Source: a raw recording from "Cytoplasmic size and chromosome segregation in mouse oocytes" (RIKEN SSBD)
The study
The authors artificially halve or double the cytoplasm of mouse oocytes, film them in meiosis I alongside controls, and ask whether cytoplasmic volume affects the acentrosomal spindle (one without centrosomes) and chromosome segregation.

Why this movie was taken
It is one recording of many, made to compare oocytes of different cytoplasmic size. Whether this one is halved, doubled or control was not recorded, nor was its stage at the first frame. Left: confocal fluorescence, a maximum projection of 11 planes 4 µm apart. Green (EGFP) is probably spindle microtubules and magenta (mCherry) probably chromosomes; both are inferred, as the archive names no markers. Right: transmitted light, middle plane only. There are 199 frames about 5.04 min apart, 0 to 998.5 min; 0.119 µm per pixel, field 53 µm. Images are smoothed, gamma 0.8, with fixed contrast per channel, so a weak channel can show mostly background; bleaching is uncorrected. Eighteen frames are missing and black. Jumps of the whole field are probably the microscope re-centring.

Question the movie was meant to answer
How do the green and magenta signals change in shape, arrangement and position over time in this oocyte, and when?

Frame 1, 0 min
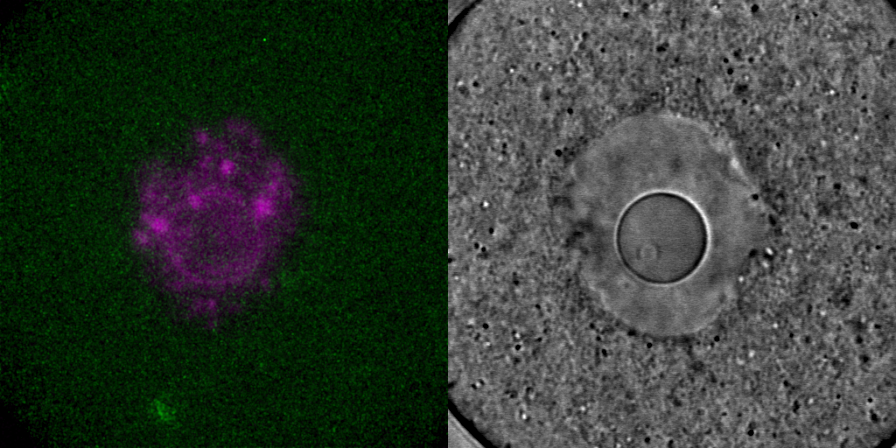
This is a mouse oocyte held in prophase I, the long arrest before meiosis I. Its nucleus, the germinal vesicle, is still present: transmitted light shows a smooth zone about 24 µm across that excludes the granular cytoplasm, with one large round nucleolus inside. The probable chromosome marker is confined to this zone, as a faint haze, a partial ring around the nucleolus and several bright foci. The foci are probably clustered pericentromeric heterochromatin, and the ring resembles the "surrounded nucleolus" arrangement typical of fully grown oocytes. The probable microtubule marker is diffuse in the cytoplasm and weaker over the nucleus, so no spindle exists yet. A small concentration in the cytoplasm may be a microtubule-organising centre. The nuclear outline is uneven, which might precede breakdown, but one frame cannot show that.

In other mouse oocytes, rising CDK1 activity dissolves the envelope and condenses the chromosomes. Lacking centrosomes, the cell uses many organising centres and chromosome-driven nucleation to build a microtubule ball, which becomes bipolar, aligns the bivalents and moves to the cortex, where a polar body forms. The experiment asks whether cytoplasmic volume changes this assembly and segregation. The arcs of cell edge suggest a diameter near 70 µm, too rough to assign this oocyte to a group.

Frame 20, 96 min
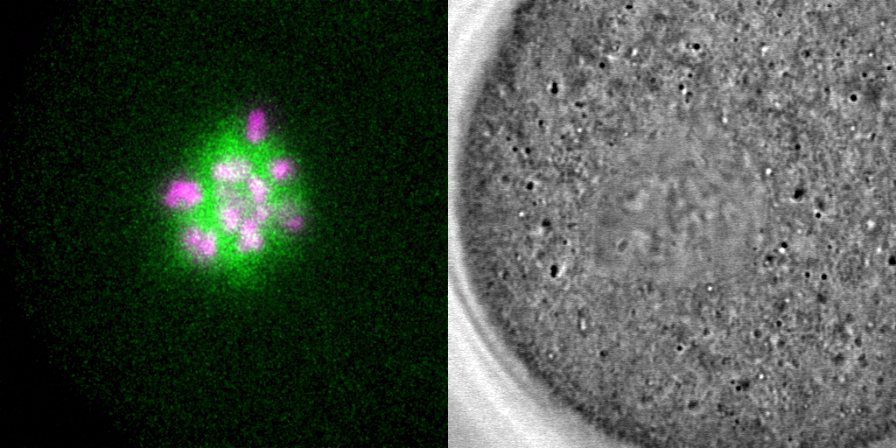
The oocyte has left prophase arrest and built an early spindle as a ball of microtubules without clear poles. The nucleolus is still round and the smooth nuclear zone intact at 45 min, though the chromatin has already begun to condense. By 50 min the nucleolus has gone and the chromatin has drawn into clumps, and by 55 min granules have invaded the zone, so germinal vesicle breakdown falls at about 45-55 min. Rising CDK1 activity would explain these changes.

Before breakdown, the microtubule foci gather at the nucleus. Two lie in the cytoplasm at 15 min; one overlies the nucleus by 20 min and both by 40-45 min, as broader patches. They are probably organising centres; in other mouse oocytes dynein stretches these along the nuclear envelope before breakdown (PMC4501430).

A patch persists among the chromosomes at 55-60 min, then microtubules spread rapidly, forming a dense mass about 15 by 18 µm by 76-96 min. This placement fits nucleation by organising centres together with chromatin through Ran-GTP.

The chromosomes have separated into compact bodies, probably bivalents, several at the ball's surface, with no metaphase plate.

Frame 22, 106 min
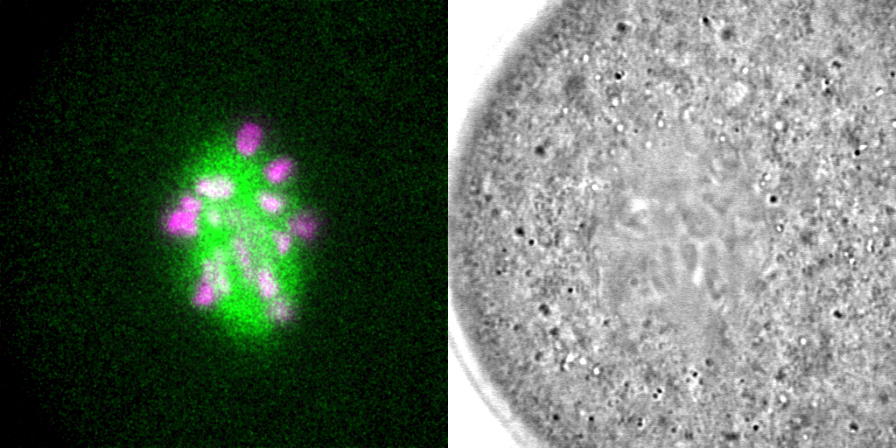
The oocyte's microtubule ball is stretching into an elongated spindle, an early step toward two poles. In ten minutes it lengthens from roughly 18 µm to about 25 µm while its width stays near 15 µm, and the microtubule signal strengthens, so polymer is probably being added as well as rearranged. In other mouse oocytes, kinesin-5 slides antiparallel microtubules apart to drive this extension. A tilted spindle turning into the imaging plane could exaggerate it.

Neither end is a focused pole yet. One end is a broad, chromosome-free cap of microtubules, while a chromosome still sits at the other.

The chromosomes spread apart with the spindle, and many lie along its edges, leaving fewer compact bodies in the middle. This suggests that growing microtubules push them outward, as in the prometaphase belt described in other mouse oocytes, although no equatorial belt has formed here. Some bodies now lie lengthwise along the axis, perhaps aligned by lateral microtubule contacts; stable kinetochore attachment cannot be judged.

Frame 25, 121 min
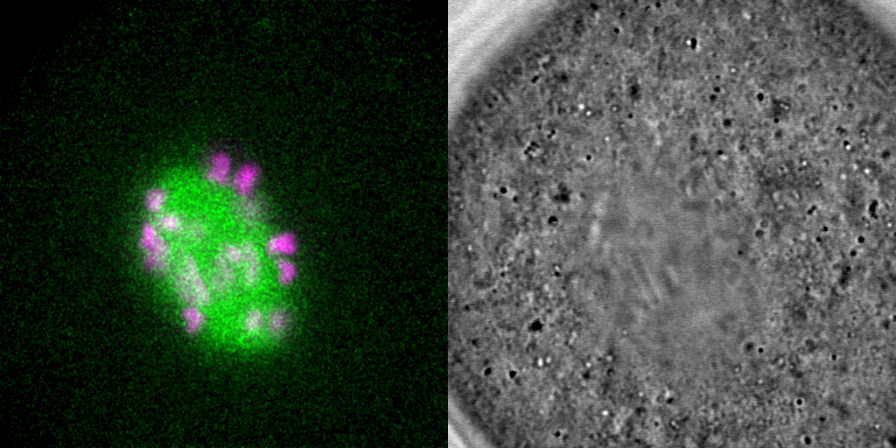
The oocyte's spindle has stopped lengthening and is filling out into a broad barrel. Its length holds near 25 µm while its width grows slightly, so the rapid extension seen up to 106 min was a brief phase. Both ends are now wide microtubule caps: the chromosome that sat at one tip lies on the shoulder beside it. Bipolarity is therefore clearer, but neither end is focused. In other mouse oocytes, gradual sorting and clustering of organising centres makes this stage slow.

The bivalents continue to spread over the spindle surface. The tight group on one flank loosens into a row by 111 min and into separate bodies by 116 min, and a pair near one end also separates. Others still lie lengthwise within the spindle, and transmitted light shows parallel rods there. The bivalents remain scattered from end to end, without a belt or plate, consistent with early prometaphase.

The long axis tilts by roughly 20°, but the whole oocyte may have turned, so active spindle rotation is unproven.

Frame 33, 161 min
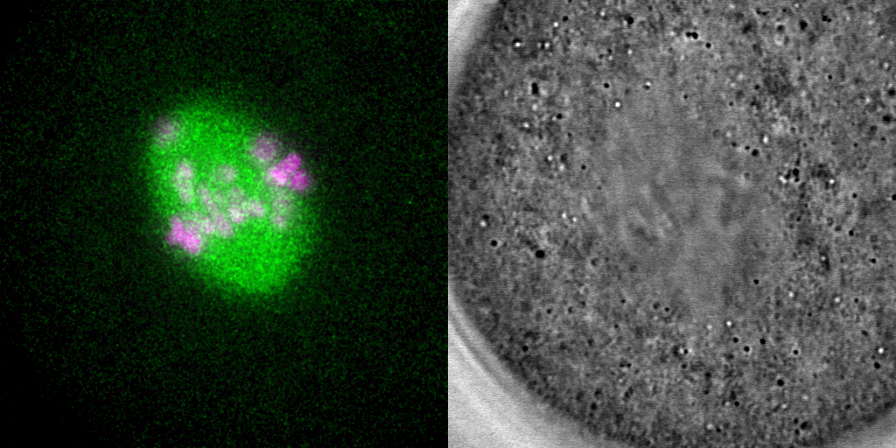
The oocyte's bivalents are now congressing: after being scattered from pole to pole, most have gathered around the middle of the spindle. Until about 141 min they remain spread out, several as rods parallel to the axis. By 146 min those nearest one end have moved inward, and by 161 min that end is a broad, chromosome-free microtubule cap. The opposite end clears later and incompletely: the pair near its tip slides down the flank, but one body remains on its shoulder.

The result is a loose, oblique band with clusters on both flanks, probably the early prometaphase belt, although the projection cannot show whether the bodies in the middle lie on the surface or inside. In other mouse oocytes, chromokinesins push chromosome arms away from the poles and lateral kinetochore contacts guide this movement before stable end-on attachment.

Spindle length stays near 25 µm, so the bivalents are rearranging within an established barrel. There is no tight metaphase plate or clear migration toward the cortex yet.

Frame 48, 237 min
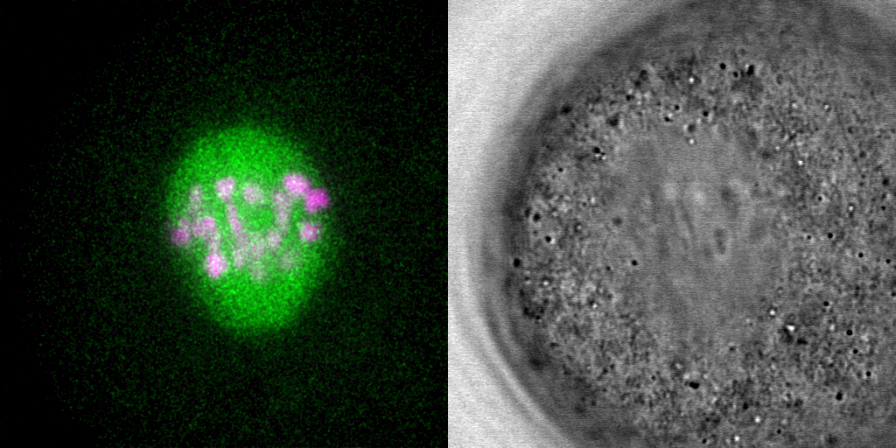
The oocyte's bivalents are now held in a belt around the spindle's middle but have not aligned into a plate. The last body left on a pole's shoulder joins the others by 187 min, leaving chromosome-free microtubule caps at both ends. Another body strays along the flank toward the opposite pole at 187 min and is back with the group by 202 min. The band then loosens and tightens repeatedly: fairly compact at 222 min, it is about 12 µm deep at 237 min.

From 202 min several bivalents form long rods parallel to the axis, some apparently 7–8 µm long at 212 min, though overlap in projection could lengthen them. They are probably stretched between opposite poles by early, still unstable kinetochore attachments; rounder bodies at the edges show no such stretch. In other mouse oocytes, stable end-on attachment takes hours.

The spindle stays near 25 µm long and broad-ended, perhaps slightly wider. It is probably moving away from the oocyte's centre in depth: its bivalents stay in focus in transmitted light while the in-focus section of granular cytoplasm shrinks from about 30 to 26 µm in radius. For a cell of about 35 µm radius this puts the spindle roughly 20–25 µm off centre. Rolling alone would not change that distance, but flattening of the cell could contribute.

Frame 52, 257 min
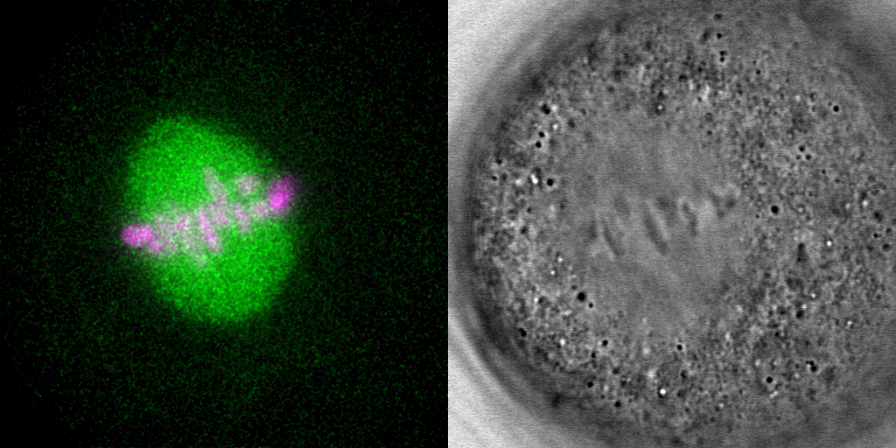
The oocyte's bivalents now form a compact band across the spindle's equator, the most plate-like arrangement so far, although part of this is probably a change of view. The belt still appears open at 237 and 242 min, with a gap near its centre, then narrows through 247 and 252 min. By 257 min most of its depth has fallen from about 12 to 6–8 µm, while it spans about 21 µm across the spindle.

A ring-shaped belt turning edge-on would collapse in just this way, and the spindle axis does turn by roughly 20° in the image. Real congression may contribute, but a metaphase plate is not proven.

Several bivalents remain rods parallel to the axis, one reaching toward a pole, consistent with continuing pull from both poles. The outermost bivalents protrude beyond the microtubules, supporting a belt that still includes the spindle surface. The spindle stays about 25–26 µm long and broad-ended, with no chromosome separation.

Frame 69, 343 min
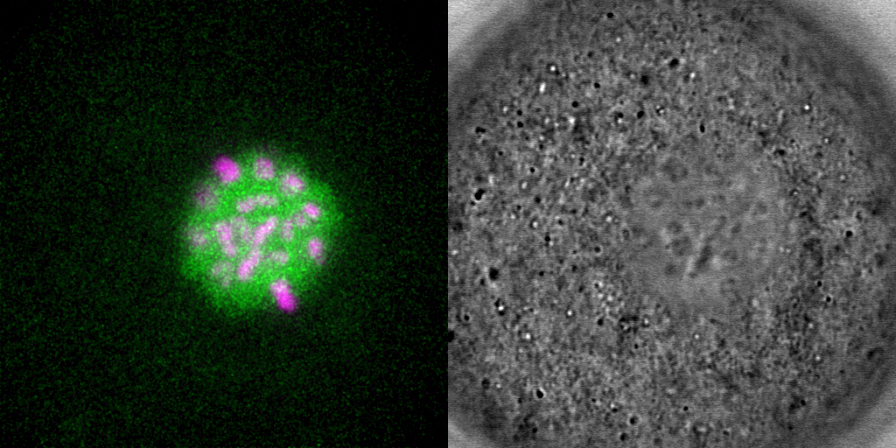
The oocyte's spindle has turned until its axis points roughly toward the viewer, revealing bivalents across the equatorial disc rather than only around its rim. Its outline shortens at 272 and 287 min and becomes a nearly round cross-section about 18 µm wide by 303 min, so this is not evidence of spindle shortening or lost bipolarity. Whether the spindle or whole oocyte turned is unclear.

About 20 bodies can be distinguished, close to the mouse's 20 bivalents. Several occupy the interior, so the compact band at 257 min was not just a hollow belt seen edge-on. The outermost still sit at or beyond the microtubule edge. In other mouse oocytes, bivalents enter the central spindle as the belt becomes a plate; depth along the axis is hidden here, so tight alignment remains unproven.

From 303 to 343 min the general arrangement persists, and between 328 and 343 min the peripheral bodies shift together around the axis, suggesting a mechanically coupled unit. Interior rods reappear, probably bivalents tilted from the viewing direction. No segregation is evident, although end-on separation would be hard to detect.

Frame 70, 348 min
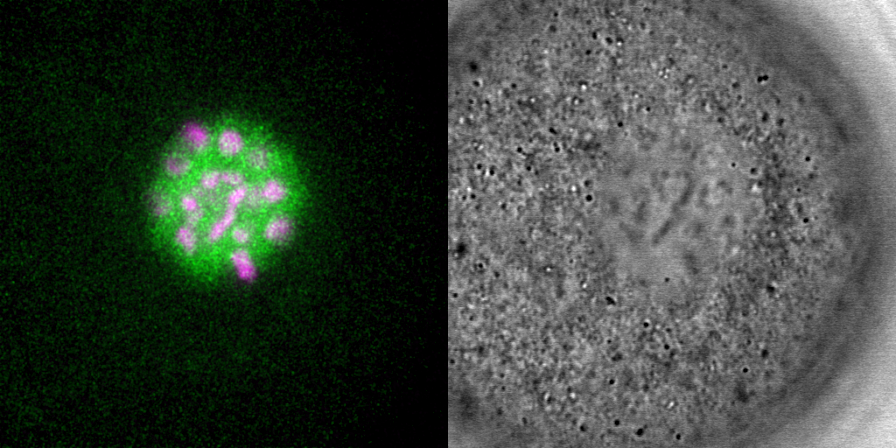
The oocyte's spindle and bivalents keep their arrangement over these five minutes, so it is still holding in prometaphase or metaphase of meiosis I and has not started segregation that this view could detect. The spindle still appears end-on, with an outline about 19–20 µm across. It moves roughly 5 µm in the field, but the oocyte's edge shifts in the same direction by a similar amount, so this is not migration toward the cortex. The peripheral bivalents keep their order and spacing and turn together by perhaps 5°, again as a coupled unit.

Inside the spindle, one rod becomes a rounder body, while two rods nearly end to end now form one thin line about 7 µm long, also visible in transmitted light. This is either one stretched bivalent or two overlapping. Most neighbours look round, so the earlier idea of tilted bivalents probably applies to individual ones not yet aligned with the axis, rather than to the whole spindle.

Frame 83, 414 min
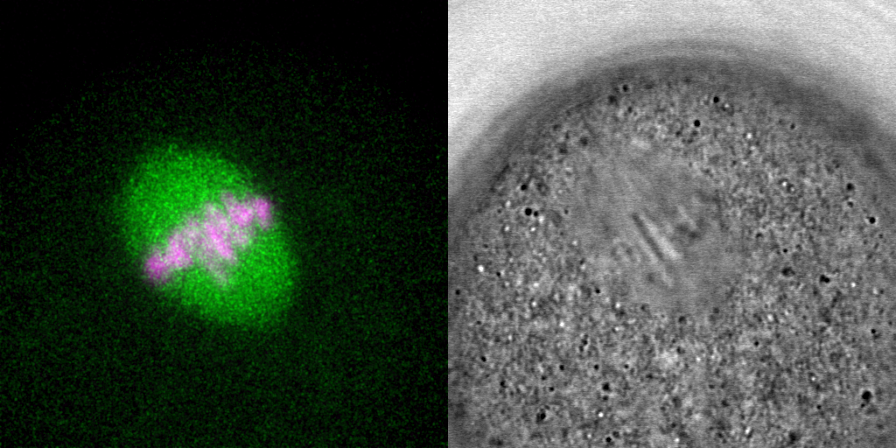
The oocyte still holds its homologues together, with the bivalents now in a plate-like band consistent with late prometaphase or metaphase I. The spindle stays roughly end-on until 383 min, then tilts through 393 and 403 min to lie nearly side-on by 414 min, about 25 µm long with broad poles. Its apparent elongation is therefore a change of view. Granules and the cell edge also shift, so the whole oocyte may have rolled.

This side view shows both spindle halves clear of chromosomes and no paired sets moving apart, so no segregation was hidden earlier. The band is mostly 6–8 µm deep, as at 257 min, but spans about 16–17 µm instead of 21 µm, so bivalents have been drawn inward. The end-on view supports this: the rim bivalent that stuck out beyond the microtubules at 348–373 min lies at the spindle's edge by 378–383 min. The spindle itself is also slightly thinner, about 17 µm against 18 µm at 257 min. Central bivalents remain long rods along the axis, also seen in transmitted light, probably under tension from both poles.

The line at 348 min again resembles two adjacent rods by 383 min, favouring two bivalents. One pole now points obliquely toward the cortex, but pole-first migration is unproven.

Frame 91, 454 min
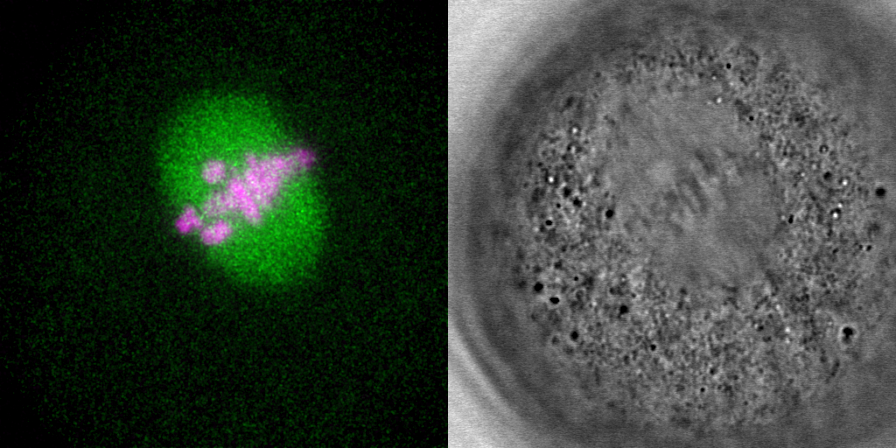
The oocyte is still in meiosis I with its homologues joined, and its plate is not yet fully aligned. The compact band lasts through 419 min, then bivalents appear scattered across about 10-12 µm of the spindle's depth from 429 to 439 min, and a narrower band returns by 449 min. The spindle outline also becomes rounder and shorter, then lengthens again to about 25 µm, so an oblique view of a disc explains much of this loosening.

Tilt alone explains the final view less well. At 454 min one rounded bivalent lies clear of the band, several micrometres toward one pole, and two others sit apart on the flank. Some bivalents are probably still correcting attachments while the central rods remain under opposing pull. The 414 min band therefore did not mark completed alignment.

The in-focus disc of granular cytoplasm shrinks from about 27 to 23 µm in radius between 414 and 429 min, while the spindle comes to lie nearer the disc's centre. Taken together, these leave the spindle roughly 25 µm from the oocyte's centre throughout, so the oocyte has probably rolled rather than moved its spindle closer to the cortex.

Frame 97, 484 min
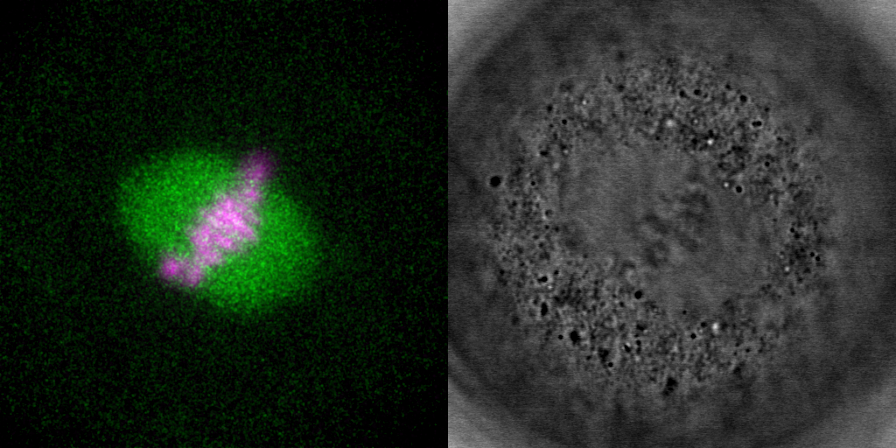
The oocyte is bringing its stray bivalents back to the spindle equator, and its plate is now about as compact as any seen so far. The rounded bivalent that lay clear of the band at 454 min has apparently rejoined it by 459 min, a shift of a few micrometres, although overlap in projection could hide it. At 464 min a thin rod instead protrudes toward the opposite pole; it is gone by 479 min. Such brief excursions fit continuing correction of attachments under pull from both poles, while a change of tilt could account for part of them.

By 484 min most of the band is about 6–7 µm deep and nearly perpendicular to the spindle axis, with both microtubule caps clear, so homologues have not begun to separate. Its outermost bivalents still project beyond the microtubules, so alignment remains imperfect.

The spindle stays near 26 µm long. Its axis turns by roughly 30° with the bivalents, as one coupled body, but rolling of the whole oocyte cannot be excluded. Its estimated distance from the oocyte's centre hardly changes, so it is not visibly migrating.

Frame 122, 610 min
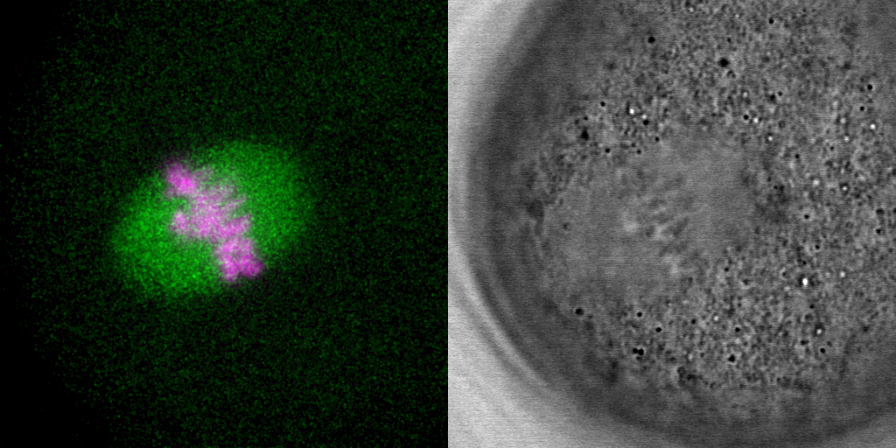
The oocyte is still holding its homologues together in a late-prometaphase or metaphase I plate, and it has probably rolled so that its off-centre spindle now shows its eccentricity in the imaging plane. The nearer pole comes to roughly 9 µm from the visible cell edge, and granular cytoplasm that ringed the spindle at 484 min lies mostly behind the opposite pole by 610 min. Yet as the spindle shifts by about 8 µm from the middle of the in-focus section, that section grows slightly, so its estimated distance from the oocyte's centre stays at roughly 25 µm. Fresh migration, which actin drives slowly in other mouse oocytes, is therefore not needed to explain the change.

The spindle axis turns steadily by about 55° together with its bivalents, while its length stays near 25 µm, so it moves as one rigid body. It is slightly thinner than at 484 min, about 16 instead of 16.5 µm.

The band's outer bivalents move in a little, its span falling by about 1–2 µm. Rods protrude first toward one pole, then at 545–570 min toward the other; a round body sits off the band at 550 min, and another at 590–610 min. Alignment therefore still fluctuates, and no homologues have separated.

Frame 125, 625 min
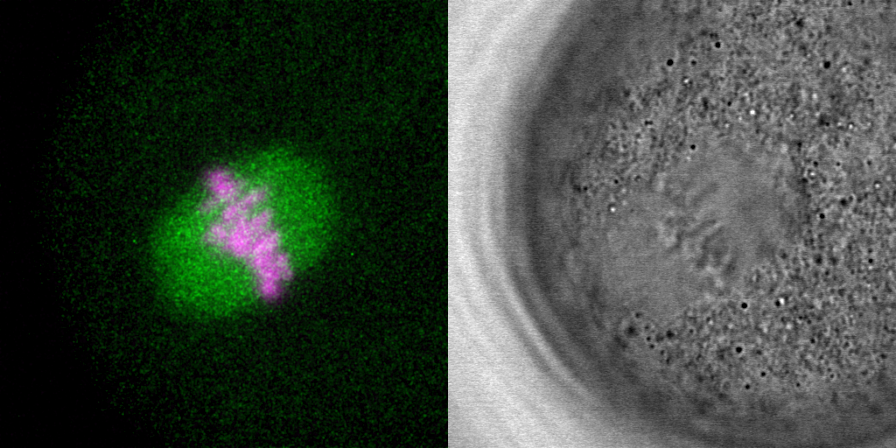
The oocyte is still adjusting its metaphase I-like plate, and its homologues remain joined. The round bivalent lying off the band toward the cortical pole stands clearest at 615 min, a few micrometres out, then sits against the band by 625 min. On the other face, rods fan toward the opposite pole at 615 and 620 min before the band tightens again. These small, reversible excursions fit bivalents oscillating under opposing kinetochore pulls, although slight tilting of the plate would also change the overlap.

Transmitted light now shows a comb-like row of parallel rods along the spindle axis, suggesting that many bivalents are stretched toward both poles. Both microtubule caps remain free of chromosomes, so anaphase has not begun.

The spindle stays about 25 µm long. It shifts by several micrometres together with the cell edge, leaving the nearer pole roughly 9 µm from the cortex, so there is no detectable migration over these 15 minutes.

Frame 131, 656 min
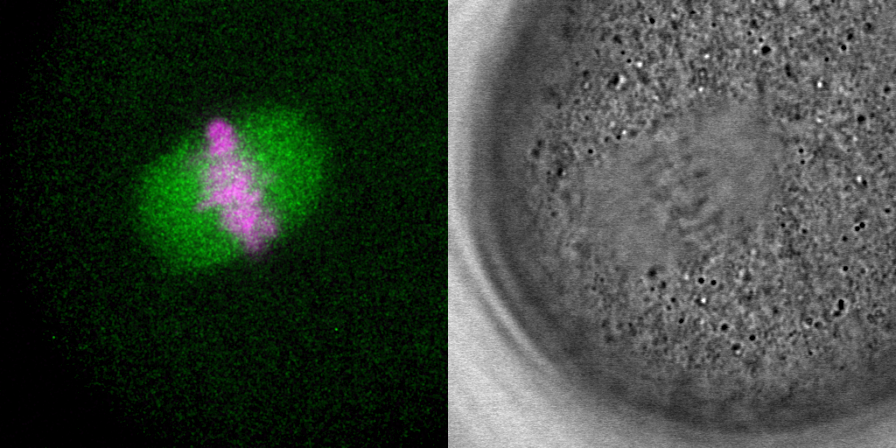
The oocyte's homologues are still joined, and its plate has gone through one more cycle of loosening and tightening. From 635 to 645 min bivalents spread over about 10 µm of the spindle's depth, first as parallel rods that suggest pull from both poles, then as separate clumps. They begin to draw together at 651 min, and by 656 min most lie within 5–6 µm, among the narrowest bands so far. Attachments are probably still adjusting, although tilting of the disc could produce part of this cycle. One rim bivalent protrudes beyond the microtubules throughout, so alignment remains incomplete.

Both polar caps stay clear of chromosomes and spindle length stays near 25 µm. In other mouse oocytes, the APC/C destroys securin and cyclin B before anaphase, but nothing here reports whether that has begun.

The nearer pole is now roughly 12 µm from the cell edge instead of 9 µm, with more granular cytoplasm between them. The spindle's estimated distance from the oocyte's centre is unchanged at roughly 25 µm, so slight rolling of the oocyte is the likelier explanation.

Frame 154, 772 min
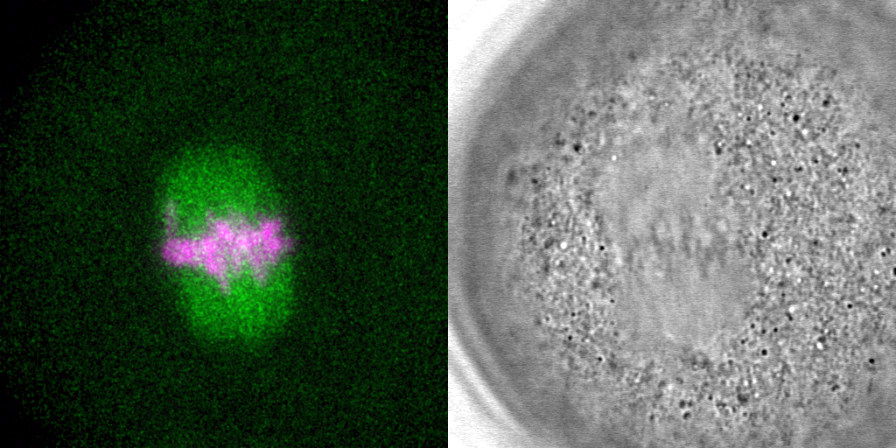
The oocyte has still not separated its homologues about 12 hours after germinal vesicle breakdown, and its plate remains compact but ragged. Three other oocytes recorded in this study enter anaphase I about 6.5–7 hours after breakdown, so this one is clearly late. A persisting spindle checkpoint signal is possible; in other mouse oocytes a single bivalent can sustain it (PMC3220673). Arrest for another reason or imaging stress would look the same.

The bivalents stay within about 6–8 µm of depth. One thin rod stands out near a flank from about 691 min and is visible in every frame after that, reaching about 3–5 µm toward the same pole; it is probably one bivalent held stretched. Shorter rods project from the opposite face at 751 and 772 min. The rim bivalent that bulged beyond the microtubules through 731 min sits at the spindle edge by 751 min, probably drawn inward. Both caps remain chromosome-free and spindle length holds near 25 µm.

The spindle and plate turn together by roughly 75°, more than half of it by 696 min. A flank, about 16 µm away, now faces the nearest cell edge rather than a pole, although oocyte rolling may contribute to the turn.

